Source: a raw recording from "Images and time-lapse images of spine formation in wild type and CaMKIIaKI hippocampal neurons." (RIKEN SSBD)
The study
The authors ask how CaMKIIalpha kinase activity and the small GTPase Rap1 regulate dendritic spines of mouse hippocampal neurons. Part of the work uses an actin turnover assay in slice cultures from wild-type or kinase-dead CaMKIIalpha (K42R) knock-in mice.

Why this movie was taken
It is the knock-in one of two such movies; the other is wild type. It shows a spine and its dendrite in an organotypic hippocampal slice, 19-22 days in vitro, by confocal time-lapse. Three panels show one field: left, DsRed2 cell fill (magenta); middle, photoactivatable GFP-actin (green); right, merge. A 200 ms, 405 nm pulse photoactivated PAGFP-actin in a single spine between frames 2 and 3 (timing and channel identities are inferred). The 23 frames are 15 s apart: two baseline frames (nominally -30 and -15 s; the gap around the pulse is unknown), then 0 to 300 s. Each panel is 6.4 x 6.6 µm, enlarged 4x and smoothed, with fixed contrast, gamma 0.75 and no bleach correction here. Black margins probably come from drift alignment. Single plane or projection is not recorded.

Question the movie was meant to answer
How does the PAGFP-actin signal in the spine behave over the five minutes after photoactivation in a kinase-dead CaMKIIalpha neuron?

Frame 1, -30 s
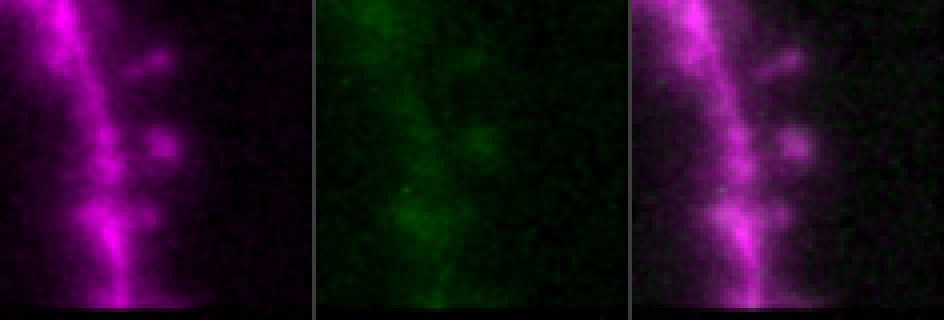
This stretch of hippocampal dendrite carries its excitatory inputs on spines: the DsRed2 fill reveals three protrusions on one side, a slender one, a round-headed spine standing off the shaft, and a short one close to a dendritic swelling. The neck of the round spine is not resolved, as expected for a structure near or below the diffraction limit.

Spine heads are typically packed with F-actin, which supports their shape and the postsynaptic density. Filaments treadmill, and in other work spine actin falls into a dynamic pool that turns over in under a minute and a stable pool lasting about 17 minutes [PMC4122166]. CaMKIIα phosphorylates regulators of actin, while its partner CaMKIIβ carries the filament-binding domain that bundles actin [PMC7582470]. The K42R mutation removes CaMKIIα's kinase activity but leaves a protein that still moves to synapses, and CaMKIIβ stays active [PMC6140109], so it can separate these roles.

Activating PAGFP-actin in one spine will mark the actin present at that moment, and its loss will report filament turnover plus escape of freed monomer through the neck.

For now the neuron is at baseline: PAGFP-actin is faint everywhere and strongest in the thick dendrite. Relative to the DsRed2 fill it is somewhat richer in the round head than in the shaft. This is probably unactivated background that already reflects actin enrichment in spines.

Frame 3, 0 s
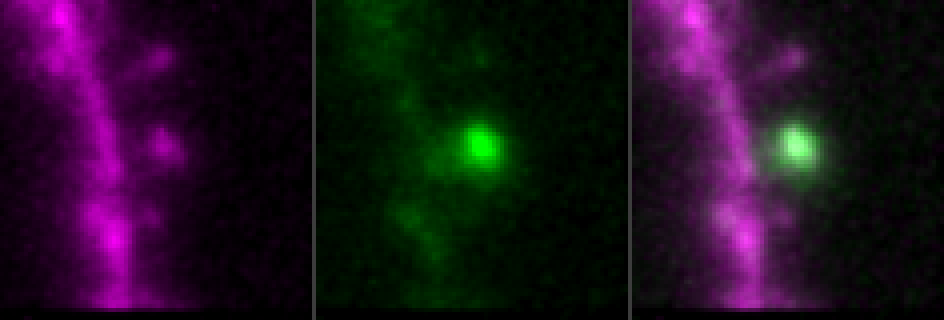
The round-headed spine now carries a marked cohort of actin: the 405 nm pulse has switched on PAGFP-actin already inside it, so the roughly tenfold jump in signal is not new polymerisation or delivery. After an unchanged baseline at -15 s, the head is intensely bright, while the neighbouring spines and the more distant dendrite stay close to baseline. The DsRed2-filled head persists without clear swelling, so the pulse did not grossly alter the spine.

The pulse marks monomers and filaments alike. In other work, actin monomers exchange between spine and dendrite in under a second [PMC4122166], so the retained signal is probably mostly filamentous. The shaft beside the spine is about twice its baseline, and the signal extends farther toward the shaft than away from it. That lopsided spread may be actin in the unresolved neck or monomer already escaping, though blur and activation beyond the head probably add to it. The head's centre is slightly clipped, which could hide a little early loss.

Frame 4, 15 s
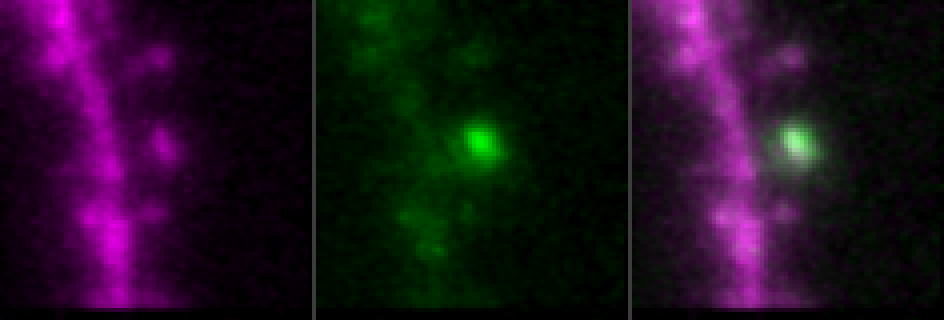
The spine has begun to lose its marked actin: within 15 s the head gives up at least a quarter of its PAGFP-actin signal, while most stays in place. The true drop is probably slightly larger, because the core was clipped at 0 s. The likely route is filament disassembly, which releases marked monomers that either escape through the neck or re-enter filaments locally, while unmarked actin from the dendrite replaces those that leave. Some bleaching or a small focus shift could add to the fall. Turnover therefore probably continues without CaMKIIα kinase activity, though one interval gives no rate.

Escape gains its first support here: as the head dims, PAGFP-actin rises slightly in the short neighbour and in dendrite 2 µm or more away, without a matching rise in DsRed2 in the dendrite. Blur from the head should have weakened as the head dimmed, so some freed actin has probably reached the dendrite and spread along it, though one frame is close to the flicker.

The remaining actin lies in a slightly oblique patch, and the DsRed2-filled head has a similar slant, so this follows the shape of the head rather than an actin rearrangement inside it.

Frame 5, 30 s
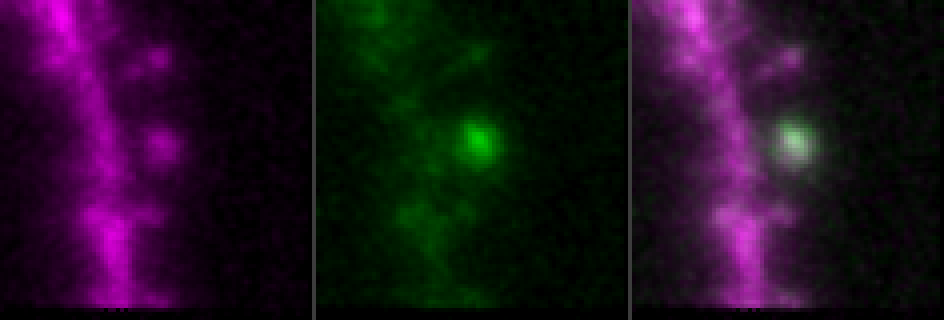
The spine keeps losing marked actin: PAGFP-actin in the round head is now down to about half of its 0 s level, while the DsRed2-filled head stays clearly visible and about as full as before. A shrinking head or one slipping out of focus should dim both signals, so filament turnover, with marked subunits replaced by unmarked actin, is now the better explanation, although GFP bleaching could still contribute. Half the cohort remaining after 30 s is expected if many subunits are still in filaments or are reused before they escape through the neck.

The freed actin also leaves a trace outside the spine. PAGFP-actin in the slender neighbour stands about a half above baseline and in the short neighbour most of the way to double, and the dendrite 2 µm or more from the head holds the modest gain it made at 15 s. DsRed2 in these places has changed much less, so a small movement or focus shift is not enough to explain it. Marked monomer has probably diffused along the dendrite and entered other spines, where it may be joining their filaments.

The head looks rounder in both channels, so the slant at 15 s was probably a matter of shape or focus.

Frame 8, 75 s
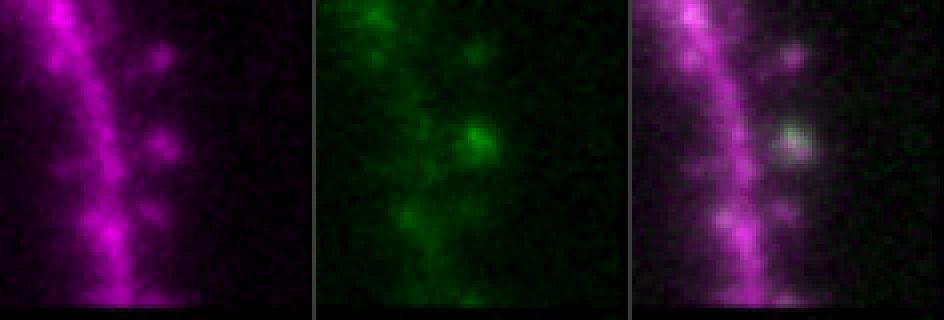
The spine keeps exchanging its marked actin for unmarked subunits: PAGFP-actin in the round head falls steadily through 45, 60 and 75 s, from about 42% to 34% and then 27% of its 0 s level. The DsRed2-filled head holds its brightness through 60 s and dips by about a seventh at 75 s, so a little of the last step may be shape or focus, but most of the loss is from a standing spine. That is expected if filaments keep disassembling and reassembling while the overall network is maintained. This strengthens the case that turnover continues without CaMKIIα kinase activity, but bleaching is uncorrected, and only comparison with wild type could show whether the rate is altered.

The amount lost per step is shrinking, which would fit a dynamic pool emptying to leave more stable filaments, though a single exponential also flattens. At 75 s the remaining signal is slightly off-centre toward the slender neighbour, and the DsRed2 head is slanted again, so shape or focus may contribute.

Both neighbouring spines and the distant dendrite still carry more PAGFP-actin than at baseline, and the neighbours are no longer gaining. Escaped actin is probably being shared along the dendrite and diluted.

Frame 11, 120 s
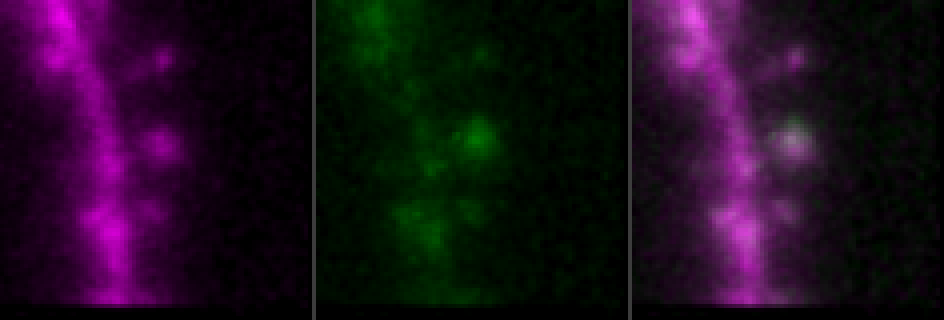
The spine has entered a slower phase of actin loss. PAGFP-actin in the round head goes on falling through 90, 105 and 120 s, from about 27% of its 0 s level to 18%. At 105 s the signal is more compact, so its centre looks brighter although the whole head has not regained actin. DsRed2 recovers at 90 s while PAGFP-actin falls further, so the loss is not just the head leaving focus. The head still stands out clearly from its neighbours, so part of the marked cohort has outlasted the early decline. Longer-lived filaments probably hold some of it, while local reuse of released monomers could slow the rest. Slower loss alone cannot separate these, and bleaching remains possible.

The DsRed2-filled head persists but changes outline from slanted to rounder, wedge-like and rounder again. Actin-driven shape fluctuation is known in other spines, but here small focus shifts are at least as likely: the slender neighbour's stalk sharpens at 105 s as a faint bump across the shaft fades. The marked actin stays slightly off-centre, toward the slender neighbour, through these changes.

The slender neighbour's PAGFP-actin has returned to about baseline by 120 s as its DsRed2 also dims, so focus may contribute. The short neighbour and the swollen dendrite remain modestly above baseline, probably with escaped actin.

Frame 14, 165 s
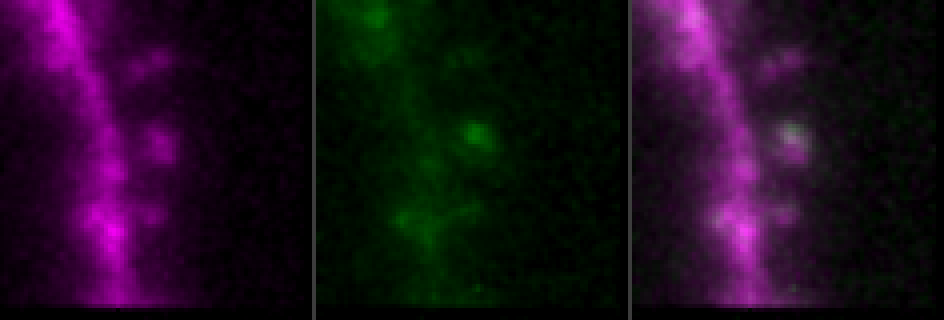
The spine goes on losing marked actin, but slowly: PAGFP-actin in the round head slips from about 18% of its 0 s level at 120 s to 13% at 165 s, with a flat step at 150 s, and becomes more compact. Its fast-exchanging actin has probably largely been replaced, leaving subunits in slower filaments or ones reused locally before they escape. A kinase-dead spine can therefore apparently keep a longer-lived fraction, perhaps helped by filament bundling through CaMKIIβ, which in other neurons maintains spines without needing kinase activity [PMC7582470] but which this movie cannot test.

In all four frames the marked actin peaks toward the slender neighbour relative to the DsRed2 fill, most clearly at 165 s, when the head looks elongated. The offset is only about 0.2 µm. The two channels elsewhere in the field line up to about 0.05 µm, so a uniform shift between them would explain only part of it.

The short neighbour shows a faint spot at 150 s and a streak at 165 s. Their shapes are brief, but this spine's PAGFP-actin remains about a half above baseline, so it may still hold some actin exported from the activated spine.

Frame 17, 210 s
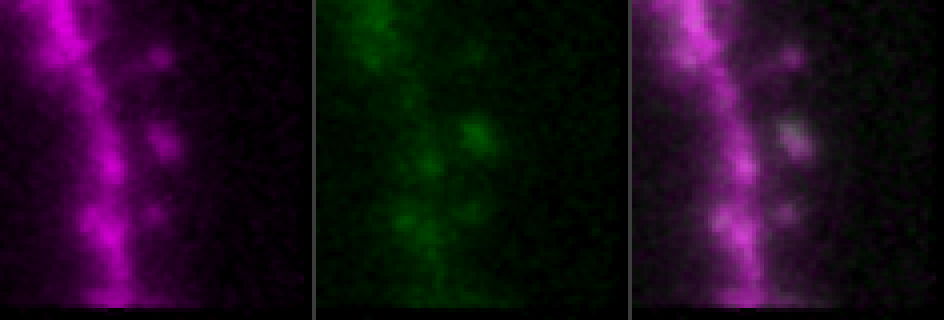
The spine's remaining marked actin drains a little further and then steadies. PAGFP-actin in the round head falls from about 13% of its 0 s level at 165 s to 9-10% at 195 s, and holds there at 210 s, when it looks broader again. The head still stands out from its neighbours three and a half minutes after the pulse, which supports a long-lived fraction in this kinase-dead spine. Slow filaments and local reuse of subunits both remain possible. Bleaching could explain part of the decline, so the true turnover may be slower still.

The DsRed2-filled head persists, rounder at 180 s and slanted by 195 s, so the spine stands while its outline fluctuates or its focus shifts. At 210 s the marked actin follows that slant, but its centre stays displaced toward the slender neighbour, so an uneven distribution of the older actin inside the head remains possible.

The streak at the short neighbour is gone by 180 s. A spot in the shaft close to the activated spine, by contrast, stays brighter than at baseline in all three frames. It may hold escaped actin, although it lies in DsRed2-rich dendrite.

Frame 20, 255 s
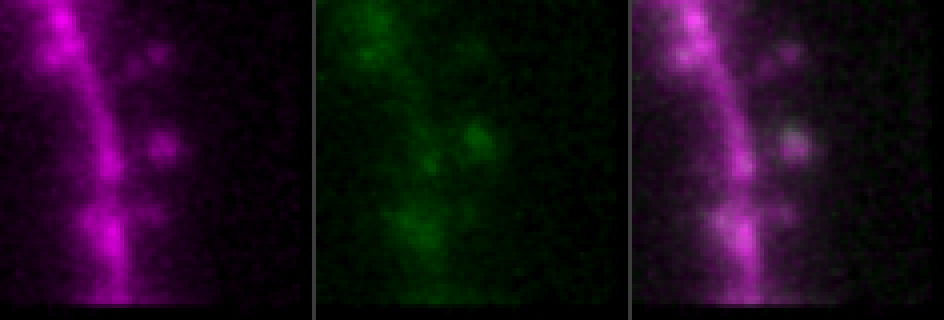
The spine is on a plateau: PAGFP-actin in the round head stays at about 8-9% of its 0 s level above baseline from 225 to 255 s, a change within flicker. Over four minutes after the pulse, the head still exceeds its neighbours, so some marked subunits probably remain in slow filaments or are being reused locally. Unactivated background now makes up about half of what is visible in the head, so the plateau looks larger to the eye than the retained cohort really is.

The DsRed2-filled head persists and goes from slanted to rounder by 240 to 255 s, with no clear swelling or collapse. Its fill is about a fifth dimmer than at the start, only a little more than the dendrite's own fading, so bleaching and a slight focus change explain most of it. Marked actin still peaks toward the slender neighbour, by more than the small misalignment between channels.

The slender neighbour's DsRed2 has fallen by about a third since baseline, more than the dendrite's, so it has probably drifted partly out of focus, or its head has shrunk. Both neighbours' PAGFP-actin is now near or below baseline, so any exported actin they took up has mostly left or been diluted. The shaft spot near the activated spine remains brighter than at baseline.

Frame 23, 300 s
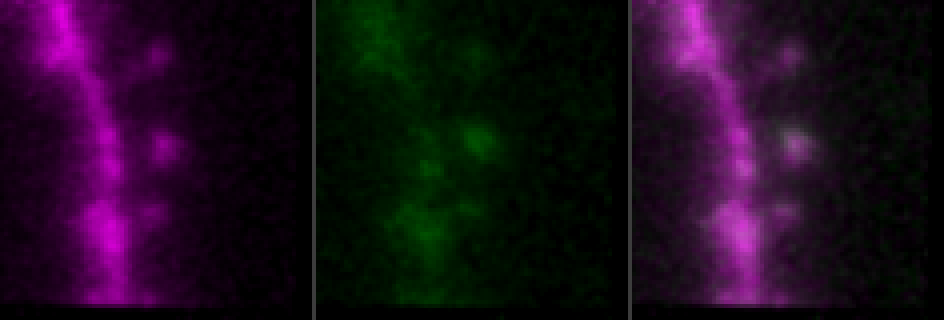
The spine is still holding the last of its marked actin. PAGFP-actin in the round head flickers between compact and broader from 255 to 300 s without net loss, staying about 8-9% of its 0 s level above baseline, and the DsRed2-filled head remains with only small outline changes. Over five minutes, then, this kinase-dead spine lost over nine tenths of its marked actin, half of it in about 35 s, and kept a small fraction above its neighbours. Rapid filament exchange followed by slower filaments or local reuse would fit. CaMKIIα kinase activity is thus apparently not essential for turnover or some retention, although CaMKIIβ is still active in these mice [PMC6140109].

The wild-type spine of the paired movie lost half its marked actin in about 17 s and kept only 1-2% at 300 s. Turnover in this kinase-dead spine is therefore about half as fast, with a larger remnant, as if its filaments were more stable. One spine per genotype cannot show that the mutation is the cause. Bleaching alone is an unlikely source of the difference unless the imaging light differed.

The marked actin still peaks toward the slender neighbour. A faint shaft spot shows no similar offset, which weakly favours a real asymmetry over a channel shift. The short neighbour's faint actin streak at 300 s is within flicker.

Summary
A dendritic spine keeps its shape with an actin network whose subunits are continually exchanged. Here, photoactivation marked the actin present in one round-headed spine of a kinase-dead CaMKIIα neuron. The head was faint at -30 and -15 s and about ten times brighter at 0 s. Marked actin then fell to half in about 35 s and to about 27% by 75 s, more slowly to 18% at 120 s, and reached a plateau of 8-10% from about 195 s. At 300 s the head still stood above its neighbours.

Throughout, the DsRed2-filled head persisted without clear swelling or collapse, fading by about a fifth, little more than the dendrite did. The spine therefore lost marked actin while its structure stood. The likely process is filament disassembly: marked monomers escape through the neck, and unmarked ones from the dendrite replace them. Escape has support, because PAGFP-actin rose modestly in both neighbouring spines and in dendrite over 2 µm away as the head dimmed, most clearly from 15 to 75 s; in the neighbours it then fell back. Filament turnover itself was not seen. Slower filaments or local reuse of subunits probably hold the remainder, and bleaching may contribute to the decline.

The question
PAGFP-actin in this spine decays quickly, then slowly, leaving a small fraction at five minutes; the frames at 15, 120, 210 and 300 s show this against the -30 s baseline. The DsRed2 fill makes spine loss or gross defocus an unlikely cause. Turnover and some retention apparently do not require CaMKIIα kinase activity, although CaMKIIβ remains active in these mice [PMC6140109]. The early time scale, under a minute, matches the dynamic pool described in other spines [PMC4122166].

In the wild-type partner movie the marked spine loses half its actin in about 17 s and keeps only 1-2% at 300 s. The kinase-dead spine is thus about twofold slower and holds more, which would fit a more stable actin network. With one spine of each genotype, differences in spine size, neck or focus could also do this, so the pair suggests but does not establish an effect of the mutation. Bleaching is uncorrected, and unactivated background makes up about half of the late signal in the head, so the stable fraction is approximate. Clipping at 0 s probably matters little.

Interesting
1. From about 60 s on, marked actin is centred 0.1-0.2 µm from the DsRed2 centre, toward the slender neighbour (clear at 120, 210 and 300 s), though the two were nearly aligned at 0 s. Slower filaments might concentrate on one side of the head, perhaps near the synapse. Confidence is low to moderate: the channels elsewhere align to about 0.05 µm, but the slender neighbour shows a smaller offset the same way. Bead calibration and super-resolution imaging with a PSD-95 marker would test it.

2. The head's outline alternates between slanted and rounder while its fill persists, possibly reflecting actin-driven shape fluctuation without kinase activity. Confidence is low, since focus shifts are at least as likely. Fast z-stacks with and without latrunculin or jasplakinolide would separate them.

3. Actin released by one spine seems to be shared: the neighbours gain PAGFP-actin for a minute or more, and a shaft spot near the activated spine stays brighter than at baseline to 300 s. Transfer is moderately likely, since the wild-type dendrite also brightens as its spine empties. Lasting capture at the shaft spot is much less certain, because it overlaps DsRed2-rich dendrite. Averaging many spines against unactivated controls would test both.

